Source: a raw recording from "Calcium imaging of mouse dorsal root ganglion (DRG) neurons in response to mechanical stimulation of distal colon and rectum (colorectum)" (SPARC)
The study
The authors keep dorsal root ganglia (DRG) connected to the colorectum ex vivo, in warm Krebs solution, and image neurons during mechanical (distension, mucosal shear) and then chemical stimulation, to characterize colorectal afferents and locate them across spinal levels.

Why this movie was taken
It is one of many routine recordings, across mice, ganglia and stimuli; it was not chosen for what it shows. This is the L2 DRG of a 25.9-week female, saline group. VGLUT2 sensory neurons express GCaMP6f (brighter when calcium rises). The stimulus, read from the file name, is probably graded distension (15 to 60 mmHg steps); onset times are not recorded. Only a small share of the neurons serve the colon. Top: widefield fluorescence, reduced in size. Bottom: same field, aligned, each spot's rise over baseline relative to its surroundings (black none, white 5%), lightly smoothed; field-wide changes are hidden, and focus shifts, movement or debris can light it up. Rings or crescents there are probably dust. 175 frames, 0 to 34.8 s (about 0.2 s apart), one in 12 of 2100, so brief events can be missed. Scale not recorded.

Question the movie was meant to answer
Do any neurons in this ganglion change calcium during the recording, and if so which, when and for how long?

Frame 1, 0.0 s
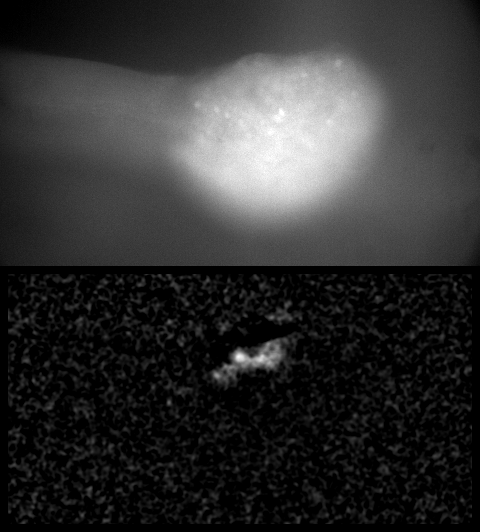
This is an L2 dorsal root ganglion with its nerve still attached: a rounded mass of sensory cell bodies joined to a paler trunk of axons. Each neuron sends one branch to the periphery and another toward the spinal cord. In a colonic afferent, wall stretch opens mechanosensitive channels at the endings and spikes travel up the axon. When they invade the cell body, voltage-gated calcium channels open and GCaMP6f brightens, with its decay outlasting the spikes. The experiment probably applies stepped distension to ask which VGLUT2 neurons respond; most cells here likely serve skin, muscle or other viscera, so few responders are expected.

At the start, a scatter of cell bodies stands out above a diffuse glow from out-of-focus, labelled tissue. Steady brightness reflects expression and depth as well as resting calcium, so it does not identify active cells. Most of the ganglion shows no local rise above baseline, but one irregular patch in its upper part is already raised, with a few soma-like spots. These could be neurons already active, yet the patch is continuous and borders a straight-edged dark band, which fits tissue movement or drifting material better. How it fades, cell by cell or as one block, should help decide.

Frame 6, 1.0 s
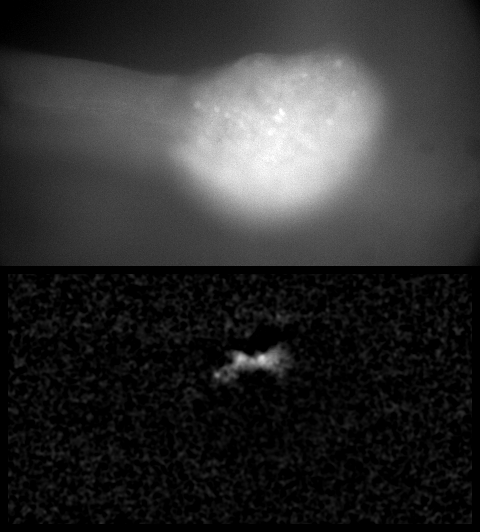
No neuron outside the raised patch in the upper ganglion shows a local calcium rise over this second, so there is still no clear responder. Inside the patch, the soma-sized spot that was strongest loses contrast and blurs into its surroundings, while its neighbour farther from the nerve becomes the sharper of the two. The third spot, nearest the nerve, weakens along with the first.

One neuron's calcium falling as another's holds could produce this. However, the dark band beside them also shrinks from its nerve-side end, its straight edge breaks up, and the faint rim beyond it fades. Such linked changes across a continuous region fit a shifting shadow, drifting material or slight tissue movement better than separate spike trains. The patch is reshaping gradually rather than fading as one block, so the test set earlier is not settled. The fluorescence view shows no distinct cell body at the two main spots; they sit on either flank of a small dark smudge. They may therefore be the smudge's edges rather than neurons, and their calcium cannot be separated from that background.

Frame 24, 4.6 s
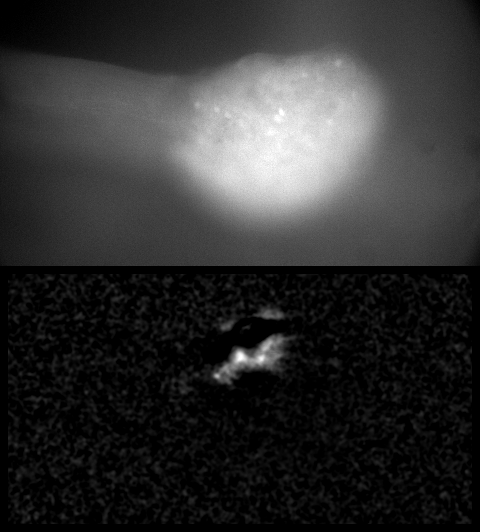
No neuron shows a separable calcium rise over these seconds; the ganglion's upper patch is more likely being displaced or shadowed, back and forth. Its dark band and far rim expand partway near 2.8 s, recede by 3.4 to 4.0 s, then return abruptly and more strongly by 4.6 s, when the soma-like spots also regain contrast. The middle spot, which lost contrast in the first second, is again the strongest.

Independently firing neurons should brighten on their own schedules and decay in place after each burst. Here rises on both sides of the band strengthen together with the darkening between them, so a common mechanical cause, such as tissue sway or overlying material rocking in the Krebs flow, fits better. This weakens the earlier reading of opposite calcium changes in neighbouring cells, though a small response inside the patch could still be masked. The brightest resting cell bodies, just outside it, stay at baseline, so no afferent can yet be tied to distension.

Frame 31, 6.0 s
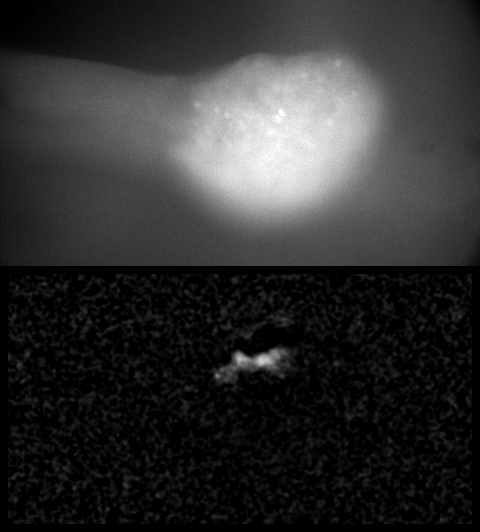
The upper ganglion appears to be settling back after the abrupt shift near 4.6 s, with no separable neuronal response. Over about 1.4 s the patch weakens gradually while the dark band retreats from its nerve-side end and the rim beyond it nearly disappears. The middle soma-like spot loses contrast, and its neighbour farther from the nerve broadens and becomes the strongest, much as in the first second.

GCaMP6f could fade this slowly as a cell body clears calcium, so the speed alone does not exclude firing. A calcium decay, however, would not also fill in a neighbouring dark band. That band runs close to the ganglion's upper margin, where a slight bulge, tilt or overlying flap would produce paired gains and losses of light. Resting cell bodies away from the patch keep their contrast, so a focus change across the ganglion is unlikely. The whole ganglion does creep sideways, across rather than along the nerve, by less than a tenth of a soma's width; what moves it is unseen. Elsewhere, no neuron rises above baseline.

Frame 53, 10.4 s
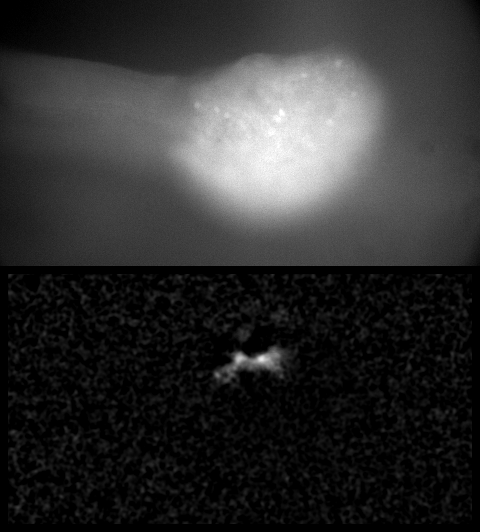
No neuron shows a separable calcium rise over these 4.4 s; the upper ganglion keeps shifting around a fairly stable arrangement. The two main soma-like spots stay in place and raised, with the one farther from the nerve still strongest. Beyond the dark band, the rim returns weakly by 6.8 s, nearly vanishes by 9.0 s, reappears more strongly at 9.6 s as the band sharpens, and is almost gone by 10.4 s.

At 9.6 s the patch dims, most clearly on the nerve side, while the rim and part of the band brighten, so the two sides do not always strengthen together, as they did at 4.6 s. The exchange reverses within a few tenths of a second. Firing could brighten cells that fast, but it would not dim their neighbours at the same moment, so a local tilt or shifting shadow fits better. Resting cell bodies elsewhere keep steady contrast, which argues against a change of focus. The persistent patch remains ambiguous: sustained calcium in a few cells is possible, but so is tissue displaced from its baseline position.

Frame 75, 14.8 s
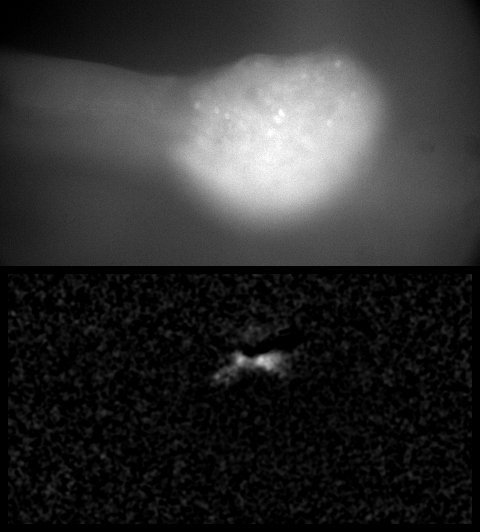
No neuron gives a separable calcium response over these 4.4 s, and the upper ganglion is still being disturbed as a unit. The dark band and the rim beyond it strengthen at 11.2 to 11.4 s and weaken by 11.8 s. At 12.0 s the patch dims for about one sampled frame while part of the band brightens beneath a broad rim; the patch is back by 12.4 s, and the dark band widens again by 13.8 s. By 14.8 s the band is long and straight-edged, reaching away from the nerve, with a broader, diffuse rim. Repeated, irregular returns to a similar pattern suggest tissue rocking or an overlying edge shifting rather than new spikes each time, though the driving force is unseen.

The two main soma-like spots remain raised, but the one farther from the nerve spreads into a broader, uneven patch without a clear cell outline. GCaMP6f usually dims within seconds once firing stops, so calcium alone would require nearly continuous spiking for 15 s, and it would not explain a dip and recovery within 0.4 s across the whole patch. A slowly adapting colonic afferent could fire through held distension, but a lasting displacement is simpler. Bright cell bodies elsewhere stay at baseline.

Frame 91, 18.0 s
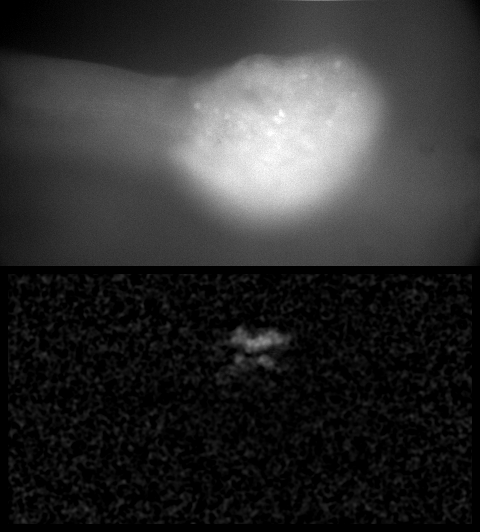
The upper ganglion is disturbed twice, first briefly near 16 s and then abruptly at 18.0 s, and no neuron gives a separable calcium response. The patch holds until 15.8 s, but at 16.0 to 16.2 s it dims together while a broad strip brightens across the band and rim. Over the next 0.4 s it flickers back and away again, and by 17.4 to 17.6 s the two main spots have recovered. Between 17.8 and 18.0 s the exchange repeats more strongly: the patch drops, and a broad, irregular strip in the former band becomes the strongest signal.

Neurons that happened to stop firing could dim, but they would not trade light with a neighbouring band in the same step, and a reversal within 0.2 s is faster than GCaMP6f normally clears. The ganglion slips sideways by less than a tenth of a soma's width just before 18.0 s, so a small mechanical disturbance probably moved a shadow or tissue fold. Only cell bodies beside the patch lose contrast; those farther away stay crisp, so the whole ganglion has not gone out of focus. The joint drop makes sustained spiking in the two spots less likely, though both persist faintly in place. Bright somata elsewhere stay at baseline.

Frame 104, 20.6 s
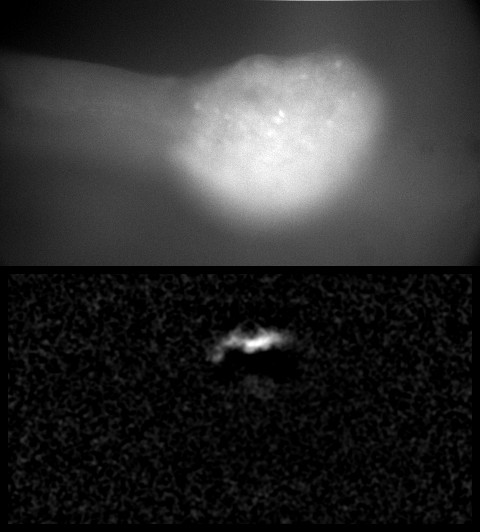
The upper ganglion stays in its shifted state after the 18 s lurch and moves further into it, still with no separable neuronal response. The bright strip, which occupies much of the former dark band, strengthens by 18.4 s and grows a hooked extension toward the nerve. It slackens near 18.8 to 19.0 s as the old patch and its spots partly return, then intensifies to 20.6 s as they disappear into a dark area, leaving a faint haze deeper in the ganglion.

Stimulated afferents could brighten for seconds, but separate cell bodies would not form one hooked strip that trades light with its neighbour. The exchange is real in the fluorescence itself: the strip gains about 7% and the old patch loses about 6% as the dark smudge between the former spots, present from the start, darkens and widens. A shadowing object or tissue fold has therefore probably moved off the strip and onto the patch. The vanished spots lay on the smudge's flanks, so its spread alone can remove them. Brighter somata outside this region stay near baseline, although faint cell bodies at the smudge's edge dim with it.

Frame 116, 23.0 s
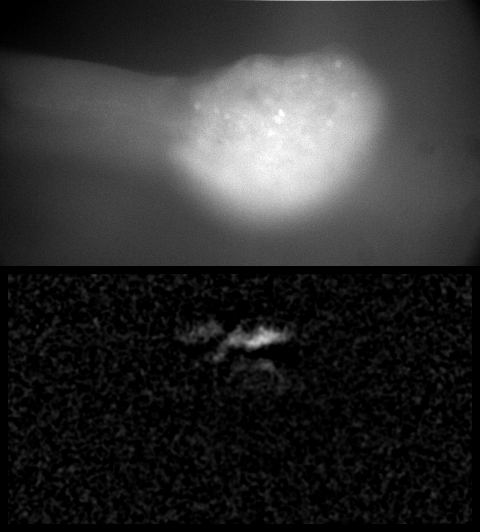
No neuron shows a separable calcium rise; instead, the shadow over the upper ganglion spreads until about 22 s, then partly withdraws by 23.0 s. At its widest it dims even the brightest pair of resting somata by about 3%, and a fainter cell between them and the smudge by about 7%. Between 22.4 and 22.8 s the ganglion slips back sideways by less than a tenth of a soma's width. By 23.0 s the hooked strip has dimmed, the dark area over the old patch has partly filled, the bright pair has recovered, and a faint curved rim appears in the haze deeper in the ganglion. GCaMP6f decay within neurons would not refill the neighbouring dark area at the same moment.

A separate patch enters through the bath by about 21.4 s and reaches the nerve's margin at 22.6 s and the ganglion's nerve-side shoulder by 23.0 s. It travels in the bath until 22.4 s and moves far too slowly for axonal spikes, so it is probably material drifting in the Krebs solution. The streak with a dark edge at 22.6 to 22.8 s lies along the nerve's margin and may partly be that margin moving. The material's arrival coincides with the relaxation, but the frames do not show that it caused it.

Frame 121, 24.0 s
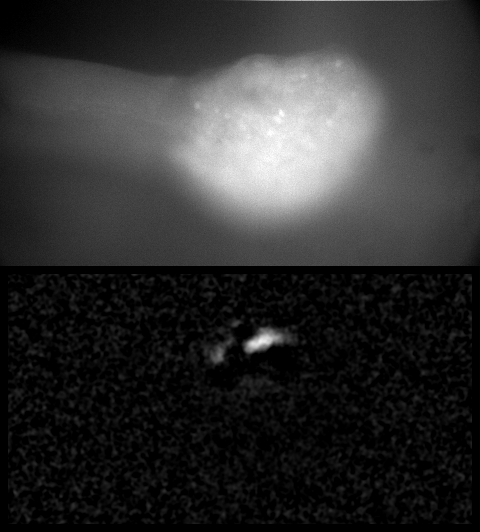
No neuron gives a separable calcium rise; the relaxation seen at 23.0 s was brief, and the upper ganglion is disturbed again. The patch that arrived through the bath moves inward over the nerve-side shoulder, rounds up by 23.2 to 23.4 s, then breaks up and is nearly gone by 24.0 s. As it arrives, the hooked strip loses its nerve-side half to a dark gap, while its far half contracts into a brighter, compact body by 23.6 s. The old hook's tip separates and strengthens nearer the nerve, and the faint curved rim deeper in the ganglion fades.

Neurons filling with calcium should brighten within fixed outlines, but this body spans several somata and its edges are redrawn within tenths of a second. The dark smudge over the old patch deepens again and cell bodies at its edge dim with it, while the ganglion as a whole stays where it was. Material passing over the surface, or nudging something loose on it, is therefore more likely. The brightest resting somata stay within 1% of baseline.

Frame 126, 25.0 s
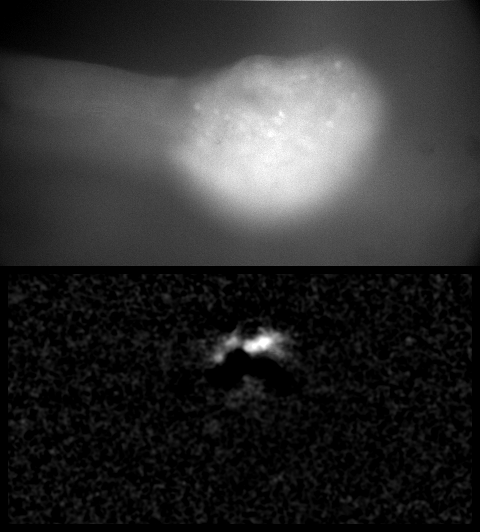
No neuron gives a separable calcium response; the upper ganglion moves further into its disturbed state. Between 24.0 and 24.2 s the whole ganglion jumps sideways, across the nerve, by about a seventh of a soma's width, in a single sampled step. The dark gap that opened as the bath material arrived fills by about 24.4 s, so the nerve-side piece rejoins the compact body as an arch. Over the next 0.6 s that body brightens and develops frayed edges, while the area beneath the arch darkens into a broad, two-lobed shape.

Afferents recruited by distension could brighten over a second, but separate somata would not merge into an arch whose inner edge follows a deepening dark area just after the ganglion is displaced. A tissue fold or shadowing object shifting along that edge fits better. Because the arch outlasts the drifting material, that material is unlikely to be its main source, though it may have nudged the tissue. A faint ring in the deeper haze, clearest at 24.6 to 24.8 s, is probably dust. The brightest pair of resting somata dims by about 3%, so the shadow reaches them again; none brightens.

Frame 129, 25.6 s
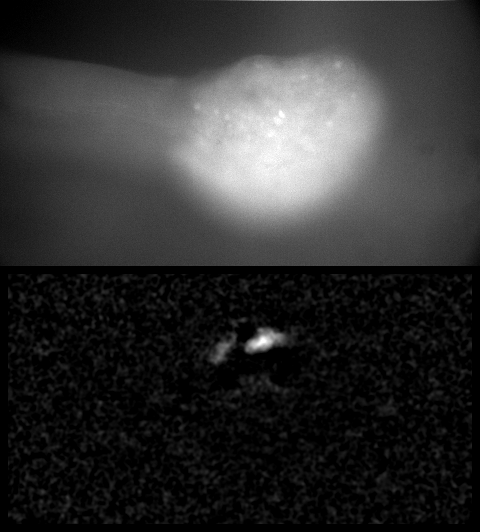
The shadow over the upper ganglion begins to withdraw, and no neuron gives a separable calcium response. The arch holds nearly steady until 25.2 s. By 25.4 s its frayed edges have withdrawn and the dark area beneath it is starting to fill. By 25.6 s a dark gap again separates the compact body from a dimmer nerve-side streak, and faint haze persists deeper in the ganglion, much as in the relaxation at 23.0 s.

GCaMP6f can dim appreciably within a few tenths of a second after a short burst, so the speed alone does not exclude neurons falling silent. But the bright pair of resting somata regains about half of the light it had lost, and its lower cell becomes crisp again, as a retreating shadow would allow. The ganglion itself stays in its displaced position, so something over its surface is probably moving rather than the ganglion returning. No new bath material is visible arriving, so this reversal does not appear to need it. The compact body persists, still too broad and changeable to assign to one neuron.

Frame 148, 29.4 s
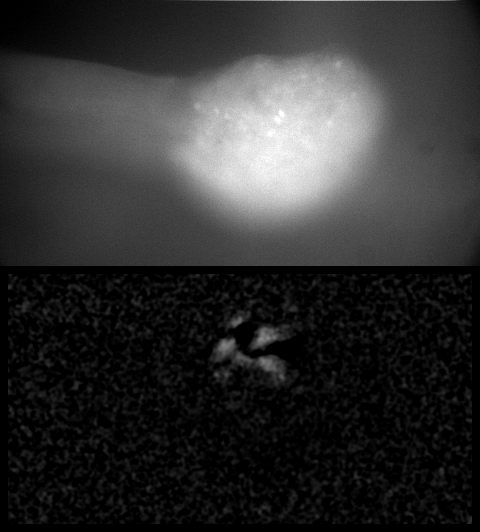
No neuron gives a separable calcium response; the upper ganglion holds its partly relaxed state for about 3 s, then shifts abruptly again. Apart from a brief strengthening at 26.2 s, the compact body, nerve-side streak and dark area beneath stay similar until 28.8 s, so the relaxation stalled rather than continuing to baseline. At 29.2 s the whole ganglion slips back sideways by about a tenth of a soma's width in one sampled step. By 29.4 s the compact body has lost much of its contrast, the dark gap beside it has widened, and much of the lower dark area has filled with a raised patch, leaving a dark wedge pointing away from the nerve.

Distension could recruit neurons within 0.6 s, but their firing would not dim one region, brighten its dark neighbour and redraw the gap between them together, just after the ganglion moves. The new patch spans several somata without clear outlines and lies roughly where the original patch vanished, so a fold or shadowing object has probably moved partway back. Small resting cell bodies beside that patch regain contrast while those farther away do not change, as expected if a local shadow lifts. The brightest somata return to baseline.

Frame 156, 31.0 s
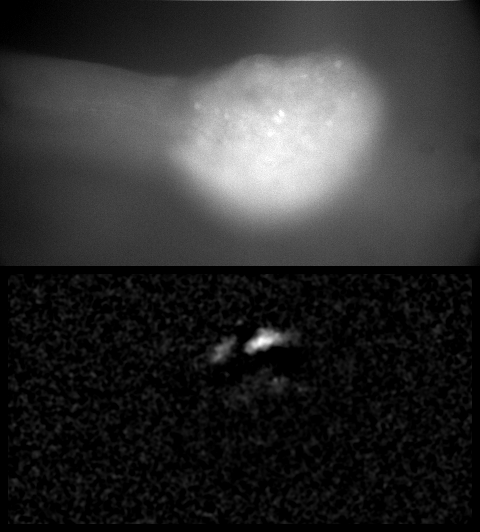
The upper ganglion flickers between two arrangements and then swings back into its disturbed state, with no convincing calcium response. Until 30.0 s the compact body and the lower patch trade light from one sampled frame to the next, so the arrangement that looks intermediate is partly an average of the two. By 30.2 s the body is regaining contrast and the lower patch is fading; after one more reversal at 30.6 s, the body is again the strongest signal by 31.0 s and the dark area beneath it has reopened. The small patch near the upper margin, clearest at 29.8 s, nearly disappears.

GCaMP6f could rise within one 0.2 s step but would not normally fall away and recover in the next two, nor would the tissue beside it darken in step. The ganglion stays in place meanwhile, so a loose flap or shadowing object moving over it is more likely.

Outside this region, a faint point emerges about three cell widths beyond the brightest pair of somata, away from the nerve. It stands about 1% above its surroundings from about 29.5 s. It overlies a faint cell body and could be a weak calcium rise, but it is narrower than other somata and appeared as the ganglion slipped, so it is only a candidate.

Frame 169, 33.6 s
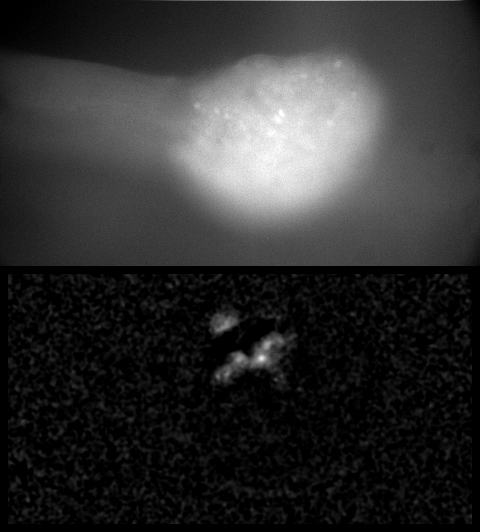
No neuron gives a convincing calcium response; the upper ganglion holds its disturbed state for about 2 s, then snaps back toward something like its early arrangement. Until 33.2 s the compact body barely changes, while the nerve-side streak joins it as an arch by 31.8 to 32.4 s and then mostly fades. The shadow again dims the brightest pair of somata by about 2%. By 33.6 s, within a single 0.2 s step, the body's site has become a dark band, the dark area beneath it has become a raised patch with one strong soma-sized spot, and a separate patch has appeared nearer the upper margin.

A distension-evoked burst could light one cell that fast, but not invert a whole region. The ganglion itself does not move at this step, and only cell bodies beside the patch regain contrast, so something over the surface has probably swung back, rather than the whole ganglion moving. The spot lies on the flank of the dark smudge, so uncovering that edge could produce it; a faint cell there is possible, but its brightness follows the region and cannot be read as firing. The faint point beyond the bright pair peaks near 31.4 s, then eases to about 0.7% above its surroundings without disappearing.

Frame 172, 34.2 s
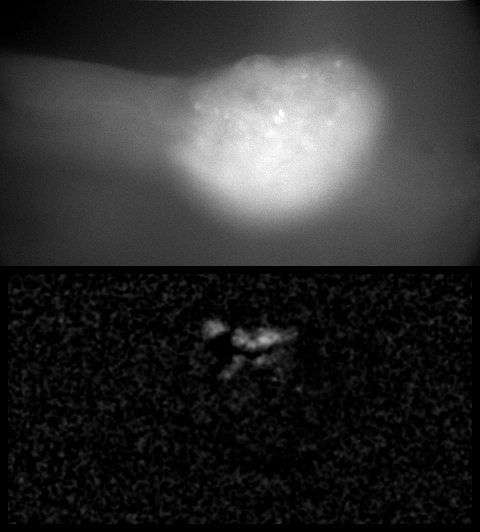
No neuron gives a convincing calcium response; the upper ganglion abandons its early-like arrangement within about half a second and swings back toward the disturbed state. The soma-sized spot is still strong at 33.8 s, when a small raised island appears in the dark band. By 34.0 s the island has grown and the patch's far arm has separated from the spot. By 34.2 s island and arm join as a strip across the former band, while the spot and the rest of its patch fade together, leaving darkness mainly on the nerve side.

Taken alone, the spot's quick rise and fall in place could pass for a brief GCaMP6f transient after a few spikes. Its surroundings fade with it, however, as the neighbouring band fills. The patch near the upper margin also slides toward the nerve by one to two soma widths between 33.6 and 34.0 s, while the ganglion stays put. Neurons cannot travel like that, so material or a loose flap moving over the surface remains likelier, though it could hide a small response. The brightest resting somata stay within about 1% of baseline.

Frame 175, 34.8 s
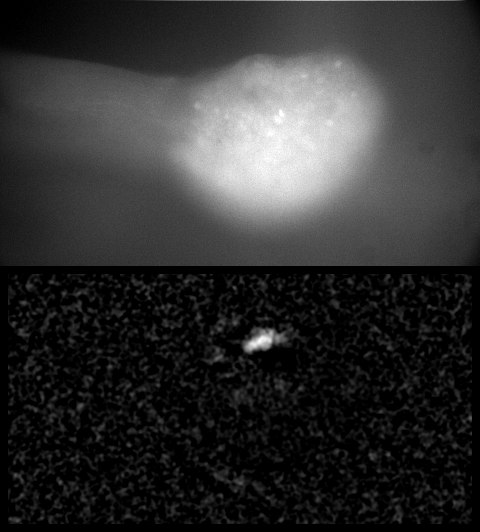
The upper ganglion completes its swing back into the disturbed state, and the recording ends without a neuronal calcium response that can be named with confidence. The strip contracts and brightens by 34.4 s, then becomes a compact body by 34.6 to 34.8 s. Over the same interval the patch near the upper margin and the remnants of the old patch fade, and the area beneath the body darkens.

A burst in a few afferents could brighten this fast, but it would not draw in the signal's borders or darken the tissue alongside. Return to an arrangement already seen favours a flap or shadow moving between recurring positions over a ganglion that is not itself moving. Resting cell bodies away from the shadow keep their contrast, so defocus does not explain the change.

The brightest somata stay near baseline. The faint point beyond them is still about 1% above its surroundings, the only soma-scale rise outside the disturbed region that lasts to the end. It is too weak and narrow to call a colonic responder, and brief or masked responses elsewhere remain possible.

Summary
In this L2 ganglion, VGLUT2 sensory neurons carry signals from the periphery toward the spinal cord. In colonic afferents, wall stretch is known to trigger spikes; when these invade the cell body, calcium enters and GCaMP6f brightens. Here no neuron showed a convincing response; the strong signals came from a mechanical or optical disturbance around a dark smudge in the upper ganglion. From 0 to 15.8 s a patch flanking the smudge stayed raised beside a fluctuating dark band, trading light with it briefly at 9.6 and 12.0 s and again near 16 s. At 18.0 s the exchange became lasting: the former band gained about 7% and the patch lost about 6%. Material drifting through the bath reached the nerve-side shoulder at 23.0 s. The region then flickered between recurring arrangements: partly back at 29.4 s, disturbed at 31.0 s, early-like at 33.6 s and disturbed again by 34.8 s. The ganglion slipped sideways by a small fraction of a soma's width just before the 18.0, 23.0, 24.4 and 29.4 s changes, but not before 33.6 s. Distant cells kept their contrast, so focus does not explain the changes.

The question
Partly. No neuron can be named as a responder with confidence. Outside the disturbed region, one faint point beyond the brightest pair of somata rises about 1% above its surroundings from about 29.5 s to the end. It overlies a faint cell body but is narrower than other somata and emerged as the ganglion slipped, so it is a weak candidate. For comparison, an L6 recording from another mouse shows a soma-sized spot rising about 6% for several seconds. Inside the region the answer is unresolved: the spots lie on the smudge's flanks and follow it. The 18.0, 29.4 and 33.6 s frames show the linked changes best. The brightest pair never rose, and dimmed by 2 to 3% near 22, 25 and 32 s as the shadow reached it. Brief, weak or deep responses and field-wide changes could be missed. Tracing work cited in PMC6513768 places the colon's upper innervation mainly at T13 to L1, so few L2 responders would be expected; their absence here does not show that L2 lacks them.

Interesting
1. The region returns to similar arrangements at irregular intervals. In another recording of this ganglion the same dark smudge is present and a strip beside it brightens from about 28 s, so a loose flap or attached material is more likely than passing debris. The cause of its movement is open; the ganglion moves across the nerve, which makes a simple pull along it less likely. Synchronized colon video and pressure, then recordings with flow paused or the nerve anchored, would help.

2. The faint point after 29.5 s may be a weakly active neuron, a deeper cell coming into view, or a settled particle. Confidence in a real brightness change is fairly high; in firing, low. Full-rate analysis with a calcium-insensitive red marker, or confocal imaging during repeated distension, could test this.

3. A few somata stay much brighter than their neighbours without a clear transient. They may express more GCaMP6f, lie shallower or hold higher resting calcium. Apart from the passing shadow, their steadiness is fairly certain at this sampling; the explanation is open. Ratiometric or lifetime calcium imaging, followed by potassium depolarization to check that they can respond, would help.

